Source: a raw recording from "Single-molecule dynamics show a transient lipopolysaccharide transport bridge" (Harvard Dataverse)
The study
The authors film single dye-labelled subunits of the LPS transport machine (LptA, B, C, D or E) in bacteria, inferred to be live Escherichia coli. By general knowledge, these proteins carry LPS from the inner to the outer membrane. Other recordings use arabinose-induced LptC variants or LpxC inhibition, with controls.

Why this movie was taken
It is one of several recordings of untreated cells made to measure spot lifetimes, not chosen for what it shows. Grey is labelled LptC, the inner-membrane-anchored subunit; tag, exact dye and the meaning of "LT16" are unknown. TIRF lights only the cell side next to the coverslip; outlines are not shown. There are 150 frames (500 ms exposure, dark gaps between), unevenly spaced by 1.03-3.53 s (mean 1.26 s), covering 0-187.7 s of a 240 s recording. No stimulus. The spot-rich crop is 30.7 µm wide (0.080 µm per pixel after 2x enlargement), lightly smoothed, with static background subtracted and fixed contrast; the brightest objects saturate. There is no bleach or drift correction. Spots can vanish by bleaching, blinking or leaving the lit zone; some may be dye on the glass.

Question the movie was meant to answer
How long do individual LptC spots remain visible in untreated cells, and how do they behave meanwhile?

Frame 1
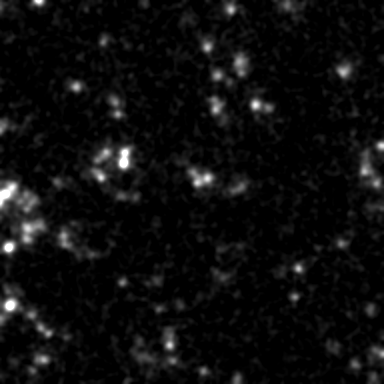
The system is the LPS export machine of *E. coli*. From other work, the ATPase LptB drives LptF and LptG to pull LPS out of the inner membrane. LptC, held there by one transmembrane helix, passes it through its periplasmic domain to LptA, whose chained copies bridge the periplasm to LptD and LptE, which insert LPS into the outer membrane. Labelled LptC can therefore report how long a complex stays put: a molecule locked into a bridge should be nearly immobile, whereas free LptC should diffuse in the membrane and smear during a 500 ms exposure.

At the start, before much bleaching, LptC already appears as compact spots, so at least some molecules probably move little within one exposure. Several spots lie in groups a few micrometres across, with fainter haze between them, as expected if several LptC molecules share one cell's lit surface; the haze may be mobile or out-of-focus protein. The brightest, saturated spots could be several LptC molecules too close to resolve, or dye on the glass, and isolated spots cannot be assigned to cells without outlines. One frame gives no lifetime; later frames will show which LptC spots persist, move or vanish, although bleaching can mimic release from a bridge.

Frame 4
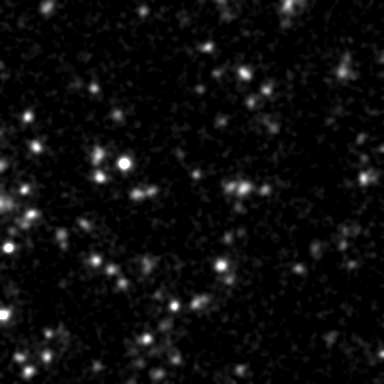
LptC behaves as at least two populations over these 4 s: a few molecules hold their place, while many others move or are visible only briefly. Several spots reappear at nearly the same position in every exposure, including the saturated one in the left-central group and a much dimmer, isolated one in the lower right. That is what LptC held in a stable transport bridge should do, although dye on the glass would look the same, especially for the saturated spots.

Around the persistent spots, LptC rearranges within about one second. The left-hand groups change pattern at each exposure, and a central row brightens by 1 s, then loses most of one end by 4 s. Compact LptC spots also appear in places that were dark or hazy. Bleaching cannot create these; LptC probably diffused into the lit membrane or slowed there, or its dye recovered from a blink. Compactness at 0 s therefore did not imply lasting anchorage. With these gaps, neighbouring mobile molecules cannot be linked confidently.

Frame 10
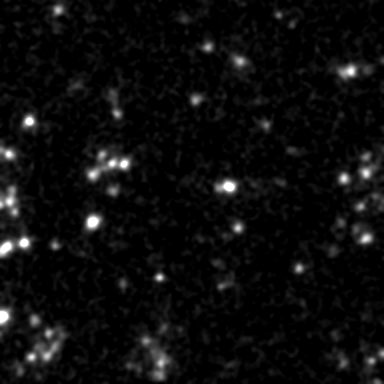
LptC continues to show a wide range of residence times. The isolated lower-right molecule and the bright left-central spot have each stayed in place for about 11 s, and part of the central row settles into a compact spot from about 6 s onward. That is what bridge-held LptC would do, but these data cannot separate it from dye on the glass. The left-central spot is dimmer at 11 s, perhaps because one of several unresolved dyes bleached or left.

Elsewhere LptC stops only briefly. About 6-7 µm away, nearer the left edge, two bright LptC spots form by 6 s; one is lost by 9 s and the other by 10 s. A new one appears by 11 s about 2.5 µm from where they were, within reach of a diffusing molecule, though neither identity nor a shared cell can be shown. LptC also thins out in the lower centre but gathers near the right edge, so bleaching alone cannot explain the pattern. Hazy clusters in the lower cells suggest mobile LptC.

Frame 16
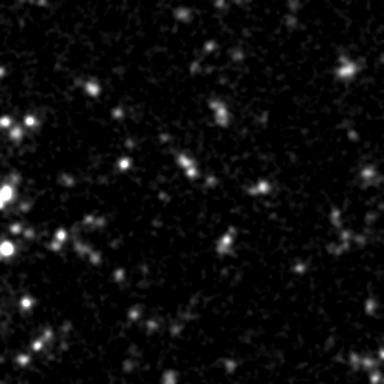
LptC keeps dividing into a long-held minority and a mobile majority. The isolated lower-right molecule and the left-central spot have now stayed put for about 19 s, and another at the upper left holds throughout this interval. Near the left edge, a dim LptC has kept its place since about 9 s, and at 18 s a brighter one stops about 0.9 µm beside it and is still there at 19 s. These are the best candidates for bridge-held LptC, though dye on the glass still fits.

The central row no longer supports the stable bridge I suggested: its compact spot is gone by 13 s, then LptC appears as dim spots strung along the same line, and by 19 s a brighter one sits nearly 3 µm away. Probably LptC was released and diffuses along one rod-shaped cell, but bleaching followed by other molecules arriving could look similar.

Saturated spots can also be unstable. A lower-left one persists to 16 s, dims by 18 s and is gone at 19 s, as if several unresolved dyes bleached or left. Conversely, a left-edge spot brightens abruptly at 19 s, perhaps because another LptC joined it.

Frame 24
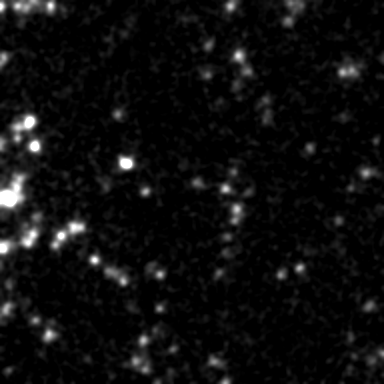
LptC is being both held and replaced. The isolated lower-right molecule and the left-central spot have now kept their places for about 29 s, and the close pair near the left edge holds together in every exposure here, as does a compact group at the upper right. A new dim spot appears right of centre at 22 s and has not moved by 29 s. Stable bridges would do this, though so would dye on the glass.

Brightness can change without the position changing. A saturated left-edge spot dims between 20 and 23 s but stays where it is, so probably one of several unresolved dyes bleached or one LptC left while others stayed.

The mobile LptC turns over much faster. A bright upper-left spot peaks at 20 s and is gone by 24 s. Another left-edge accumulation fades by 25 s, then saturates again at 28 s. A central bright spot appears at 28 s and splits by 29 s. Reappearances like these mean bleaching is not the whole story: LptC probably diffuses in from membrane outside the lit zone, although blinking could contribute.

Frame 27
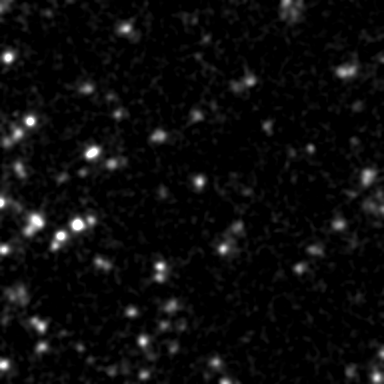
LptC is lost from one of its longest-held sites while other molecules stay held. The left-central spot, fixed since 0 s, is still compact at 31 s, but its site is dark at 33 s. In those exposures several LptC spots are strung over roughly 3 µm beside it, and by 33 s a bright one sits nearly 3 µm away. LptC was probably released and dispersed along a rod, but bleaching of the held dye while mobile molecules passed would look the same, and identities cannot be traced.

The isolated lower-right molecule, the upper-right pair and the close pair near the left edge all keep their places to 33 s, so the bridge reading still stands for these, though not proven. Next to that left pair, LptC fades to a faint streak by 30 s, then returns as a saturated spot at 31 s that remains at 33 s. Held and exchanging LptC lying in one line fits a shared cell, weakly favouring protein over dye on glass for the left pair.

The large left-edge accumulation collapses between 29 and 30 s; movement out of the lit zone explains this better than many dyes bleaching together.

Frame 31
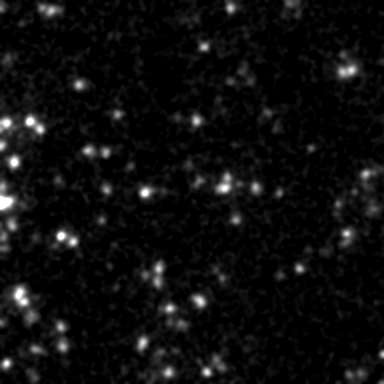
LptC stays held at a few sites while mobile LptC trades places around them. The isolated lower-right molecule, the upper-right pair and the bright member of the left pair hold to about 38 s, the last now for some 20 s. The left pair's dim member, fixed since about 9 s, stays until 37 s and has almost gone at 38 s: release from a bridge or a single dye bleaching would look the same.

The saturated neighbour noted at 31-33 s fades over several exposures and is gone by 37 s, so it was only a stop. From 34 s another spot lies about 3.4 µm from the held one, pauses for an exposure, then appears in steps of roughly 1.2 µm until it is about 1 µm away. If this is one LptC, it is probably pausing and diffusing along the membrane.

In a lower-left cell, hazy LptC becomes a bright compact spot by 34-35 s, as if mobile molecules slowed or were briefly captured. LptC also rebuilds its left-edge accumulation and a central row, favouring arrival from unlit membrane, although blinking may contribute.

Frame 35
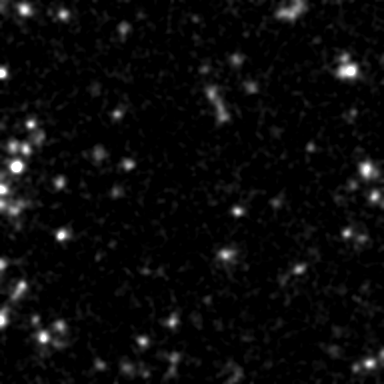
LptC near the left-pair spot stops only briefly and is lost, while that spot outlasts it. The held LptC keeps its place to 43 s, as do the isolated lower-right molecule and the upper-right pair. The neighbour about 1 µm away at 38 s is replaced by two LptC spots spread along a roughly 3 µm line, which then vanish between 40 and 42 s. The held spot briefly brightens, so one molecule may have overlapped it, but binding is not shown.

LptC captured in a lower-left cell stays saturated to 40 s, dims by 42 s and is a streak about 1.3 µm long at 43 s, probably mobile again after partial loss. In the upper centre, a compact spot becomes a streak of just over 2 µm within about 1 s. That is far for one membrane protein in a 500 ms exposure, so several LptC molecules are likelier. The central row also disperses by 43 s; bleaching could contribute.

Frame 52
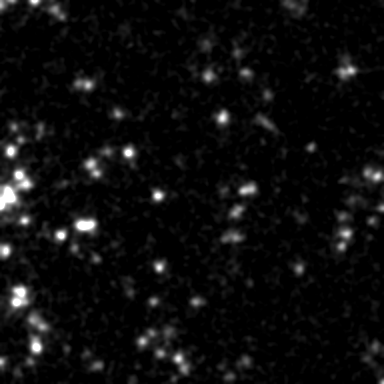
LptC still splits into a held minority and an exchanging majority, but the held spots fall into two settings. Added up over the 64 s so far, mobile LptC traces rods about 1 µm wide and several micrometres long, the shape of single cells. The isolated lower-right molecule and the dim one right of centre, fixed since 22 s, lie well over 1 µm from any clear rod, so dye on the glass now suits them better than bridges; the dim upper-left one sits beside a rod's end. Within the rods, the left-pair spot has held for 46 s, and others in the lower cells and at the right since 28 and 37 s. These are better bridge candidates. A bright one at the upper left edge, fixed since about 10 s, is lost after 43 s.

Around the left-pair spot, LptC comes and goes: it has companions 1-3 µm away by 47 s, a branched cluster at 53 s and a saturated pair about 2 µm away at 64 s. Just above, a streak at 50 s becomes spots roughly 2.4 µm apart at 53 s, and one of these then keeps its site through 64 s, as if captured.

The left-edge accumulation thins by 60 s and saturates again by 64 s. Overall signal has fallen by only about an eighth, so bleaching alone cannot explain these short visits.

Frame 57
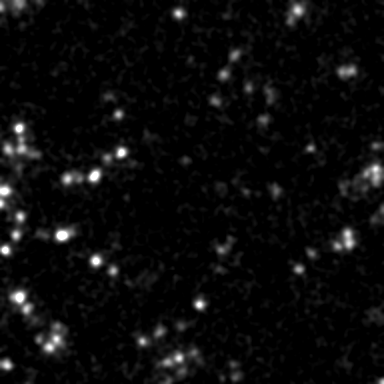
LptC shows a short stop and an apparent release in one area, while the long-held sites endure. In the lower left-centre, one LptC stays compact from 64 to 68 s, becomes a dim line of spots about 2 µm long at 69 s, and has almost gone by 71 s. Bleaching would not leave that line, so I favour release into diffusion, though other molecules could contribute. The reverse occurs nearby: faint streaks at 68 s give way to a compact spot that holds its place through 71 s, as if mobile LptC were captured.

Near the emptied left-central site, another LptC keeps its place to 69 s, then appears about 0.5 µm away at 71 s. The left-pair spot has not shifted, so this is movement or replacement, not stage drift. That held spot brightens at 66 and 71 s as neighbours pass, but never relocates.

The LptC captured just above it, the isolated lower-right molecule, the two dim fixed spots and the upper-right pair persist to 71 s. The central row fades.

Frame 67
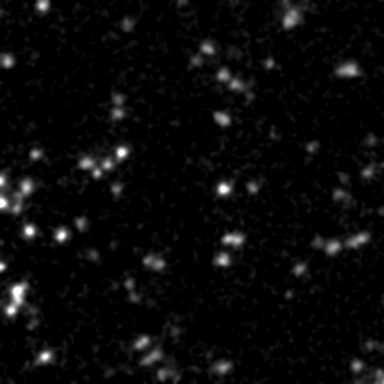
LptC stays held at most of the same sites to 83 s, including the left-pair spot, the one captured above it, the bright one that shifted into place at 71 s, the isolated lower-right molecule, both dim fixed spots and the upper-right pair. Persistence alone still cannot separate bridge-held protein from dye on the glass.

Beside the left-pair spot, LptC visits one position repeatedly. It appears about 1.8 µm away at 73 s, is absent at 74 s, and is compact in nearly the same place from 79 s, dimming by 83 s. Re-capture at a favoured site is possible, but so is one blinking dye or chance return within a narrow cell. Below the held spot, a compact LptC pair smears into a dim streak by 73 s and is gone by 74 s, as if released or lost from the lit zone.

On the right, LptC held since 37 s disappears from its site between 81 and 82 s, a stay of about 44 s, and by 83 s LptC spreads there into a line about 4 µm long, probably along a rod-shaped cell. Release fits, but so does a dye bleaching as others pass. The central row brightens again at 73 s, so its earlier fading was not simply permanent bleaching.

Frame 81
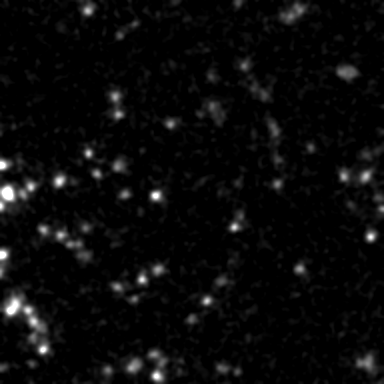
LptC is lost from several held sites, each within one or two exposures. One member of the upper-right pair, fixed since about 10 s, dims at 87 s and is gone at 88 s; the other stays but is dim and blurred. LptC held in the lower cells since 28 s also goes at 88 s. Above the left-pair spot, the bright LptC that settled at 71 s stays to 95 s, about 24 s, and is gone by 98 s. Release or bleaching fits each loss. The left-pair spot holds to 100 s and dims at 101 s, while the LptC just above it, the isolated lower-right molecule and the two dim fixed spots persist.

Beside the left-pair spot, LptC gathers about 2.4 µm away at 98 s, then by 101 s dim spots line up through the held site over nearly 4 µm, as if mobile LptC dispersed along a rod. In the centre, LptC forms a 6-7 µm line at 89 s, thins by 94 s and returns by 98 s. Bleaching cannot produce that return; a long cell or two end-to-end cells exchanging LptC with unlit membrane probably could.

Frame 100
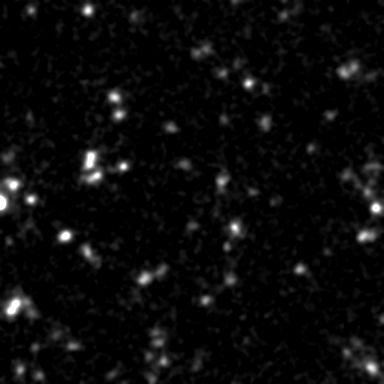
LptC's held set turns over inside the cells. The left-pair spot, fixed since 18 s and already dim at 101 s, is gone at 102 s, ending a stay of about 83 s. Release fits, but so does bleaching. LptC then keeps passing through that cell, with a saturated close pair 1-2 µm away at 105 s and a branched cluster at 108 s; a bright spot about 0.3 µm from the old site at 125 s is therefore a later arrival. At 102 s another LptC stops about 0.2 µm from the place the left-central spot left at 33 s, and holds to 125 s, so that region can hold LptC again.

In the centre, LptC concentrates into a saturated spot that wanders within about 0.8 µm from 113 to 121 s, then is gone by 125 s, leaving weaker spots nearby. Several mobile molecules probably gathered and dispersed. A lower-centre spot, fixed since 97 s, disappears at 116 s and returns to its site at 125 s, through blinking or renewed capture. Many LptC spots also crowd the left edge at 117 s; bleaching cannot produce that gain, so arrival from unlit membrane remains likely. The isolated lower-right molecule and the two dim fixed spots keep their places.

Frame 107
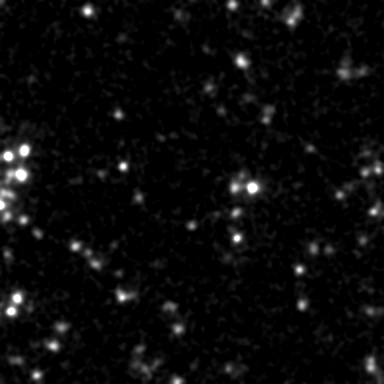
LptC ends one long stay and begins new ones. The left-central cluster breaks up between 125 and 128 s, and the LptC held in it since 54 s goes with it, after about 72 s; release and bleaching both fit. In the lower centre-left, a compact LptC is in place from 131 s. About 2.8 µm from the isolated lower-right molecule, a dim spot appears by 128 s, flickers near 130 s and is compact to 134 s. It could be a single LptC captured from the mobile pool, though blink recovery or dye landing on the glass is possible. The isolated molecule, the two dim fixed spots, a bright one near the top left and the one that stopped at 102 s beside the cluster all hold.

In the lower left-centre, LptC nearly vanishes at 126 s, returns within a second, then forms a line about 3 µm long by 132 s along the same diagonal. Bleaching cannot produce that return; exchange along one rod-shaped cell probably does. In the centre, a saturated spot appears by 131 s and shifts roughly 1 µm by 134 s while staying compact. This suggests slow movement of LptC, perhaps several unresolved molecules, or replacement between exposures, so compactness does not prove bridge anchorage.

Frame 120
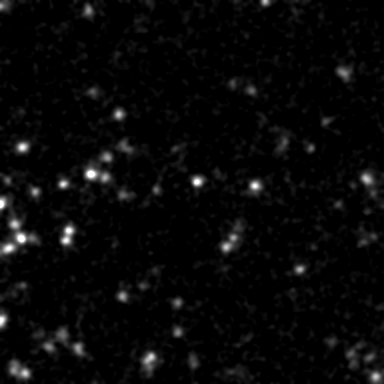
Most LptC stops end within seconds, while a few LptC molecules outlast this interval. The LptC that stopped beside the left-central cluster at 102 s is gone at 135 s, after about 32 s. The one near the isolated lower-right molecule is already gone at 136 s, and only faint signal reappears near that site at 141-145 s, so the capture was brief or its dye bleached or blinked. The isolated molecule, the upper-left dim one and the one right of centre keep their places to 150 s. The top-left LptC falls to about half its brightness at 133-135 s without moving, as if one of two dyes bleached. In the lower centre-left, another LptC stays fixed for these 16 s while its hazy companion comes and goes, making it a new bridge candidate, or dye on glass.

In the centre, LptC fades at 139 s, returns saturated at 141 s about 1.3 µm from its 136 s position, spreads into a dim streak at 147 s and is compact again at 150 s. Mobile LptC probably exchanges there, although blinking may contribute.

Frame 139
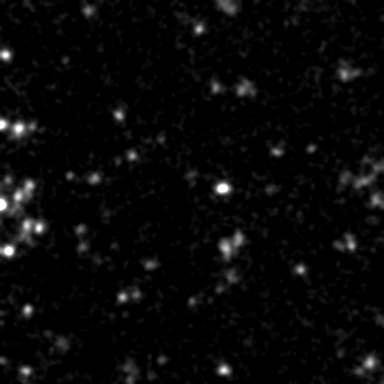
Long-held LptC outlasts the surrounding traffic: the isolated lower-right molecule and the two dim fixed spots remain to 174 s. The top-left LptC and the lower centre-left candidate also keep their places, the latter now for about 40 s. If these are single dyes, such survival argues that bleaching rarely sets the length of short stops, though dye on glass still fits.

Mobile LptC keeps sharing lines. The central row shows several spots over 3-4.5 µm at 166-170 s, then one saturated spot by 174 s, probably because molecules gathered while others left the lit zone. In the lower left-centre, a bright spot appears at 154 s, gives way to dim spots along the diagonal by 161 s, and reappears at 170 s within about 0.3 µm of its earlier site. Repeated capture is possible, as are blinking or chance return. In the upper centre, LptC stays near one place from 154 to 170 s, then becomes a broad patch at 174 s, consistent with release into diffusion.

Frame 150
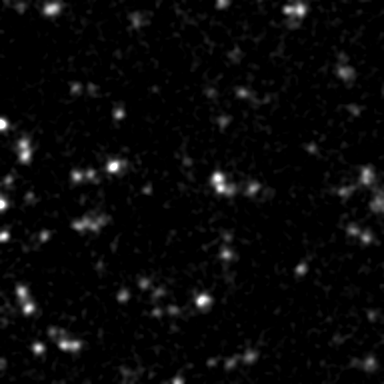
LptC ends the movie as it began, with a few long-held molecules amid rapid exchange. The isolated lower-right molecule and the upper-left dim one have kept their sites for about 188 s, the one right of centre since 22 s, and the lower centre-left candidate for about 57 s. The top-left LptC holds until 185 s, then is missing at 188 s: release, bleaching or a blink. By now mobile LptC has traced the cells clearly, and the lower-right, right-of-centre and top-left spots lie 1.6 µm or more outside the clear rods, so dye on the glass fits them best; the lower centre-left one sits at a rod's end.

Left of centre, LptC appears by 176 s and stays fixed through 188 s while companions come and go, suggesting an intermediate stop, perhaps capture into a bridge. In the central row, the LptC left at 174 s also keeps its place to 188 s while other spots come and go beside it over about 5 µm. Nearby, a left-edge cell loses its clustered LptC by 179 s, regains it by 183 s and thins again by 185 s. Bleaching cannot produce these regains, so mobile LptC probably re-enters from unlit membrane.

Stays unfinished at 188 s are minimum lifetimes.

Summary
From other work, LptC is an inner-membrane-anchored subunit that passes LPS from LptB2FG to the LptA bridge, which leads to LptD/E in the outer membrane (PMC8727689). LptC in an assembled bridge should stay put, while free LptC should diffuse.

Throughout the movie, LptC shows both behaviours. Added up over time, mobile LptC traces rod-shaped cells; one central rod is about 4 µm long and 0.9 µm wide. Inside the rods LptC stops for seconds, spreads into streaks or rows and gathers again, probably exchanging with unlit membrane: the left-edge accumulation collapses by 30 s and rebuilds by 38 s, and the central row fades and brightens again at 73 s. Within or at the ends of the rods, a dozen or so LptC spots also hold one site for roughly 20 to 80 s, then usually go within one or two exposures. The original left-central spot lasts from 0 to 31 s and the left-pair spot from 18 to 101 s. The longest-lived spots are different. An isolated lower-right one (0-188 s) and one right of centre (22-188 s) lie 1.6 µm or more outside the clear rods and are probably dye on the glass; an upper-left one (0-188 s), beside a rod's end, is ambiguous. LptC is still abundant at 188 s, so bleaching has not emptied the field.

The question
Partly answered. About four in five brighter LptC spots are not found again at their site in the next exposures, so most visits last about a second or a few. A minority in the cells stays for tens of seconds: about 24 s (71-95 s), 32 s (102-134 s), 44 s (37-81 s), 59 s (28-87 s), 72 s (54-126 s) and 83 s (18-101 s), and at least 57 s for one unfinished at 188 s. Short-lived LptC disperses, reappears nearby or vanishes; held LptC scarcely moves. The 69-71 s frames show the likeliest release, 31-33 s and 101-102 s the loss of held LptC, and 113-125 s gathering and loss.

These selected stays are neither a lifetime distribution nor a bridge dissociation rate. Abrupt loss can be release, bleaching or a blink, and uneven gaps and crowding blur identities. Spots off the cells lasting 166 s or more suggest that some dyes survive much longer than most stays, but they are few and perhaps not labelled LptC.

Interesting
1. LptC is held again near a vacated place: the left-central spot leaves at 33 s, and from 102 to 134 s another is fixed about 0.2 µm away. An LptB2FG or LptA-LptD site there might recapture LptC. Confidence is low, because chance return within a small cell fits; the offset is larger than either spot's scatter, so one blinking dye at a fixed point is less likely. Track LptC with labelled LptD or LptF, using fixed cells to measure blinking.

2. LptC converges into a saturated spot that wanders and then disperses, as at 113-125 s. Molecules might cluster temporarily or share a confined membrane region. I am fairly sure that signal gathers, but unsure of true clustering. Compare brightness with single-dye steps, simulate random overlap and use two-colour LptC.

3. LptC held within the cells barely moves for tens of seconds. Outer-membrane LptD could anchor it through LptA: in other work, outer-membrane proteins are restricted in mobility, and a colicin that links them to the inner-membrane protein TolA slows TolA to match (PMC5852019). Confidence is moderate for real holding and low for the bridge as its cause. Add outlines and cell-free controls, then deplete LptA or use LptC unable to bind it: in-cell stays should become rarer or shorter, while spots off the cells should not change.

